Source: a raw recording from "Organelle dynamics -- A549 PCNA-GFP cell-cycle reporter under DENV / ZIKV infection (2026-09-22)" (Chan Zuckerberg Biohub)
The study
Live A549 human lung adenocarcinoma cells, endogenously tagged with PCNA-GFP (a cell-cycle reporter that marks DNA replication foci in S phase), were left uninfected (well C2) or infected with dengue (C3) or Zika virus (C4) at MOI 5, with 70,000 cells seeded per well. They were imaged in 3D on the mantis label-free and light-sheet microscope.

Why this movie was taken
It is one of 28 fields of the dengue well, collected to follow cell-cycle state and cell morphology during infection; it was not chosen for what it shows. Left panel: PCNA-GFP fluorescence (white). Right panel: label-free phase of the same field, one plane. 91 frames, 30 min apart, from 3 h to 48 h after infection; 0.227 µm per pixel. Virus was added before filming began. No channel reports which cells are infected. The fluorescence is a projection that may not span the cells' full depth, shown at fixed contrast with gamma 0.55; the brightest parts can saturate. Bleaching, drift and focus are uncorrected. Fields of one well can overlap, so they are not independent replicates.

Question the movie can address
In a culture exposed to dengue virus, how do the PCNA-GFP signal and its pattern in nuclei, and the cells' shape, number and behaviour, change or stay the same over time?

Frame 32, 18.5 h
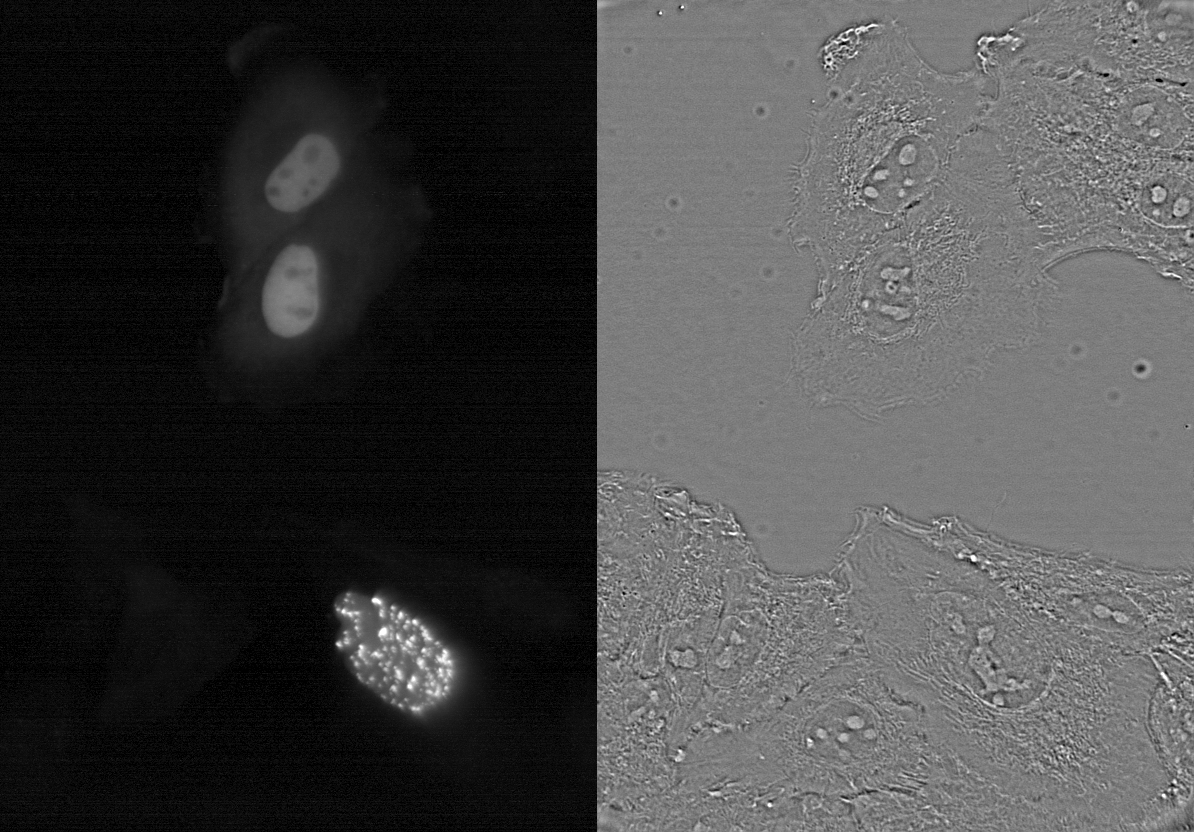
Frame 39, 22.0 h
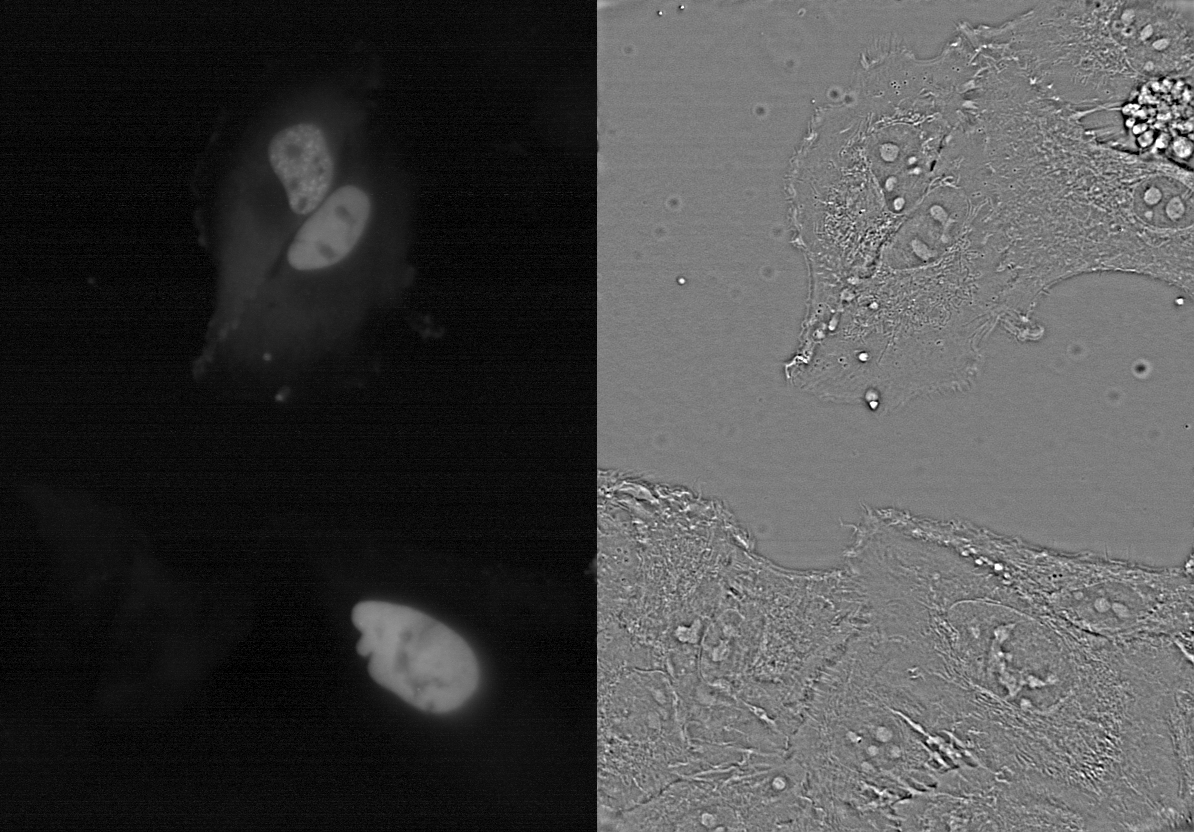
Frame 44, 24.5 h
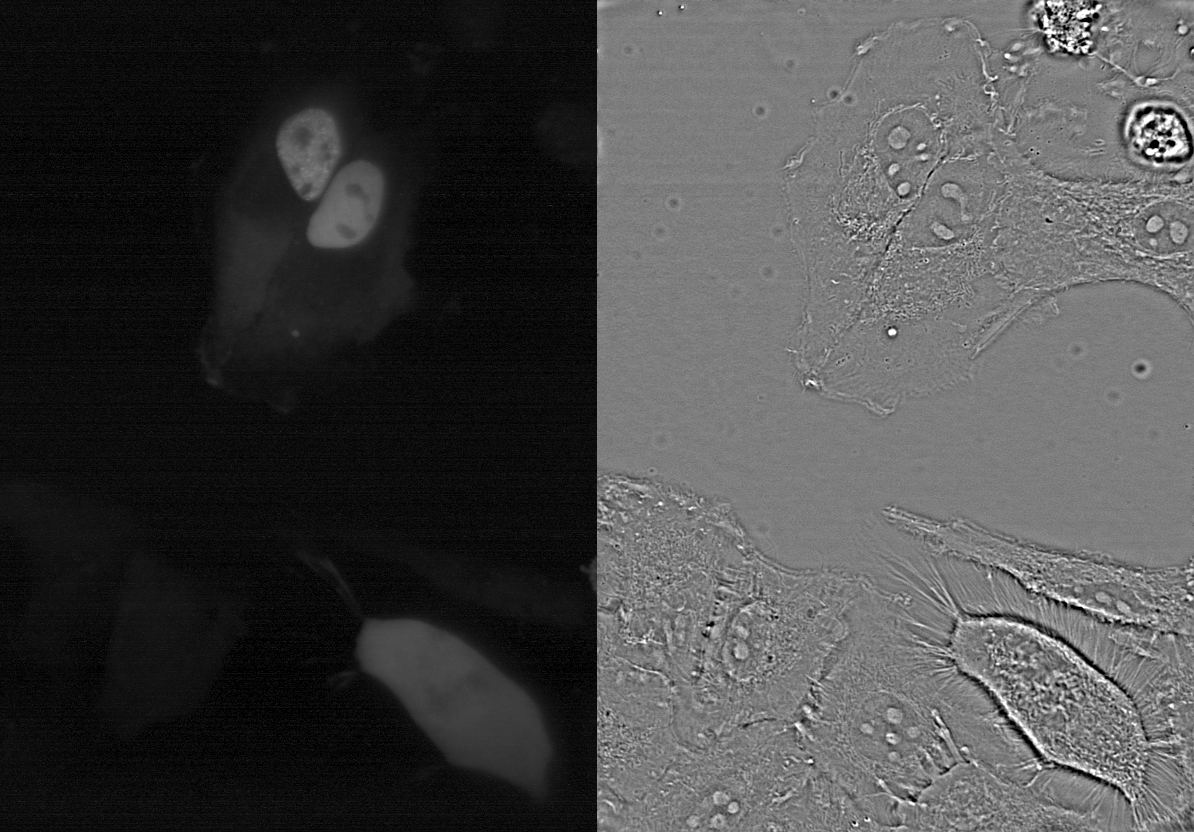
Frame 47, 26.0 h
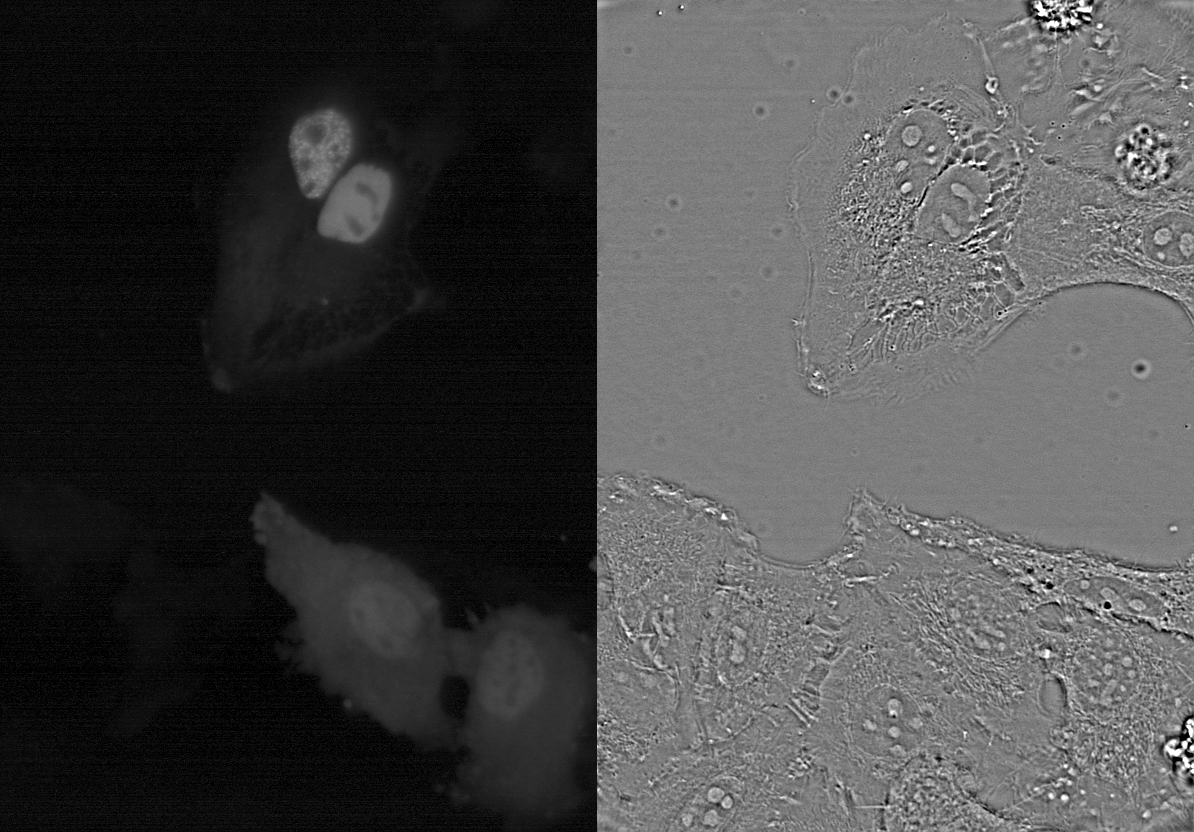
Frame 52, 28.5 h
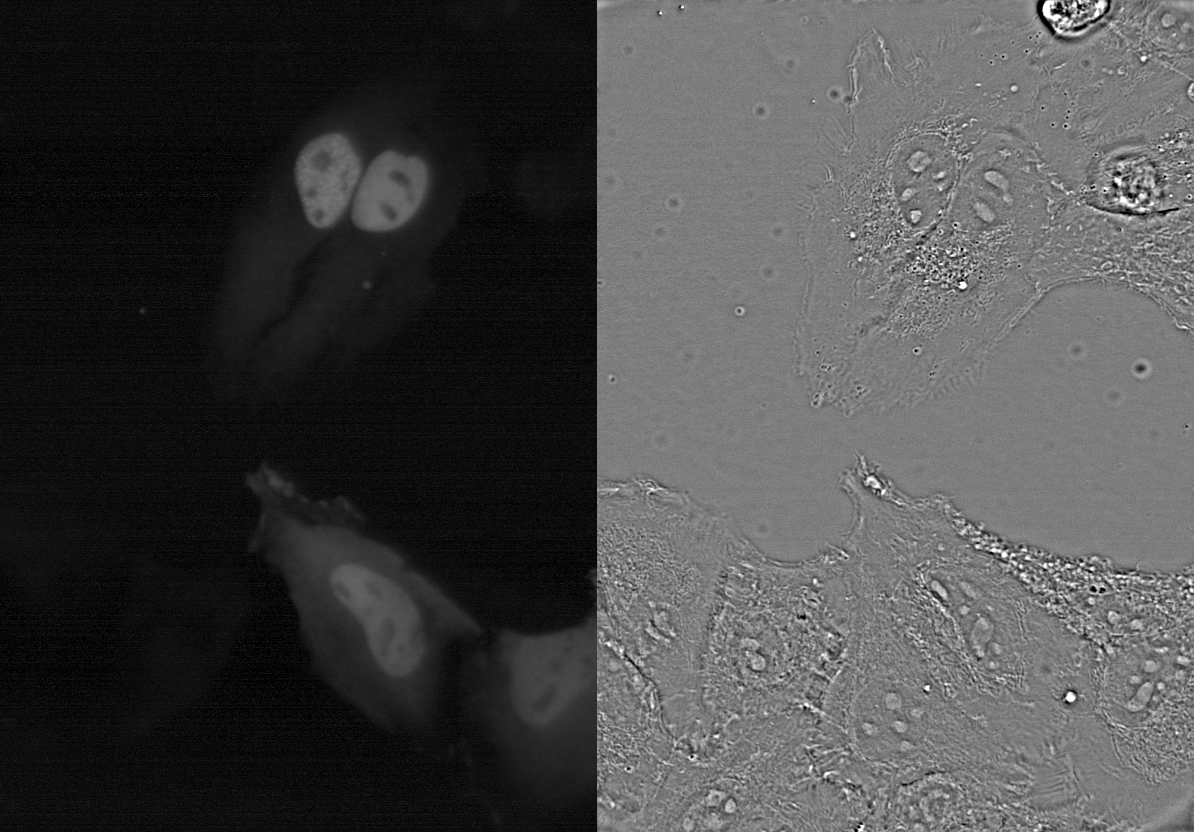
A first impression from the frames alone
Sister cells have opposite fates: the one that enters S phase dies, the one that stays out survives. Seen: the upper sister's PCNA breaks into foci between 18.5 and 19.0 h and the cell collapses at 29.5 h. Its touching sister keeps smooth PCNA to 48 h, about 38 h after division. They share a mother, light dose, neighbours and virus exposure. Inference: S phase may make a sublethal stress lethal, non-cycling may protect, or infection may have differed. This is one pair, and sister divergence also occurs without infection.

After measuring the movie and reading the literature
Sister cells diverge, but replication does not predict death
In a dengue-exposed culture one of two sister cells began copying its DNA and died while the other did neither, but of the only two such mismatched pairs found, the second showed the exact reverse, so the pattern is not a rule and looks like ordinary sister-to-sister variation.

The claim that replication decides which sister dies did not survive its main test. Only 2 of 6 scored pairs differed in S entry, and they went opposite ways. Tests of infection, p21, caspase and control pairs could not be made.

The observation itself is real. After the isolated cell divided by 10 h, its daughters lay side by side. The upper daughter's PCNA broke into replication foci within one frame at 19.0 h (focus index 0.079 to 0.248) and kept an S-like pattern for about 10 h. At 29.5 h the cell blebbed and its nucleus shrank to a bright ball, an apoptosis-like course (inference from shape). The lower daughter stayed smooth (0.08-0.10) and attached to 48 h. The nuclei touch, and phase shows the collapse too, so projection or display cannot easily explain it. The pair already differed in nuclear PCNA at 12 h.

Other pairs do not follow. In the same movie a second mother divided at 25.5 h; her right daughter was smooth in all frames seen until 33 h, then became a rounded granular mass, while her equally smooth sister survived. In field 0211 the pattern reverses: the daughter that entered S at 18.5 h was alive at 48 h and the one never seen with foci fragmented at 47 h. In 0106 one smooth sister died at 43.5 h and the other was shrunken by 48 h; a second smooth pair survived. In 0020 two presumed sisters both entered S; one died at 21.5 h after its foci had gone, one lived. In all, 2 of 4 sisters seen in S died, against 3 of 8 not seen in S.

Some evidence leans the other way. The S fraction is nominally higher. Of four further cells noticed because they died, three had been in S earlier and one had stayed smooth. Non-S deaths in 0211 and 0106 came late, and survivors may die after filming. A modest risk is therefore not excluded; scoring was unblinded and some pairs were viewed only every two to three hours.

In two control fields no GFP-positive cell collapsed in sampled frames, though an unlabelled dead-looking body was present in one throughout; 0090 cells passed S and divided. Whether virus causes the deaths is untested.

Sisters making different proliferation-quiescence decisions is already published without virus (PMC8703172), and quiescence has been linked to survival in lung cancer cells, A549 among the lines used (PMC11876327). What remains new is only the dengue-exposed setting.

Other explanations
S entry makes a sublethal stress lethal. For: pair 1; a focal 0211 cell died at 12.5 h; two other cells died hours after finishing S. Against: reversed pair 3, 2 of 4 S sisters alive at 48 h, 3 of 8 non-S sisters dead. Not a rule here; a modest or late effect is not excluded. About 10%.
Non-cycling protects. Against: 3 of 8 non-S sisters died, plus one smooth 0020 cell. About 5%.
Unequal infection or viral load between sisters. Untestable: no channel reports infection. Compatible with the best explanation; it could set who dies.
Death unrelated to virus (light, culture stress). No GFP-positive collapse in sampled frames of two control fields argues against a large baseline in labelled cells, but an unlabelled granular, dead-looking body is present in control 0090 from the first frame to the last, 0188 was seen only as a contact sheet, and all controls are from one well.
Imaging artefact for the observation. Very unlikely.
A short or faint S phase missed in a 'smooth' sister. Unlikely where frames are dense, since foci elsewhere lasted about 5 h or more, but pairs 4 and 5 were viewed about every 2 h without an index and late 0211 frames about every 3 h or less.

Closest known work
Nearest opened: PMC8703172 (selected passages): after one mitosis one daughter can enter or stay in temporary quiescence while the other does not, in mouse 3T3 and prostate cancer cells. Same: sister divergence in cycling. Different: p27/Cdt1 reporters, no virus, no link to death in the passages read.
PMC11876327 (opened, selected passages): A549 and other lung cancer cells with endogenously tagged PCNA; p21-dependent quiescence downstream of replication stress and a survival advantage from p21. Same: cell line, reporter idea, 'quiescent survive' proposal. Different: p21 and chemotherapy, no dengue.
PMC7271993 (abstract; opened, passages in a check of limited use): time-lapse test of cell-cycle dependence of TRAIL-induced death; no virus.
PMC5364389, PMC5464964 (abstracts only) and PMC6303304 (abstract only): daughter G1 arrest via p21, PCNA as reporter, sister correlations in division and apoptosis under drug.
What is left as new: only that such divergence is seen in dengue-exposed A549 cells, which is a setting and not a mechanism. I found no paper on dengue-exposed sister pairs scored by PCNA, but searches were few.

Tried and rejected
Focus or saturation artefact: rejected, the two nuclei touch and only one changes texture, and no saturated pixels were counted.
Fade of the survivor's PCNA as biology: not claimed, bleaching uncorrected.
The younger right sister's rounding as mitosis: rejected, it begins 8 h after division and the mass persists to 48 h. It lies partly outside the field.
The index for merged nuclei (0211, many frames) and for the dim younger pair (mask included cytoplasm) is not used alone; those calls rest mainly on images.
0106 bottom-left pair: one nucleus gained foci at about 19.5 h beside a smooth one, but they leave the frame, so it is unscored.
Not run: blinded scoring, a significance test (too few pairs), control sister scoring.

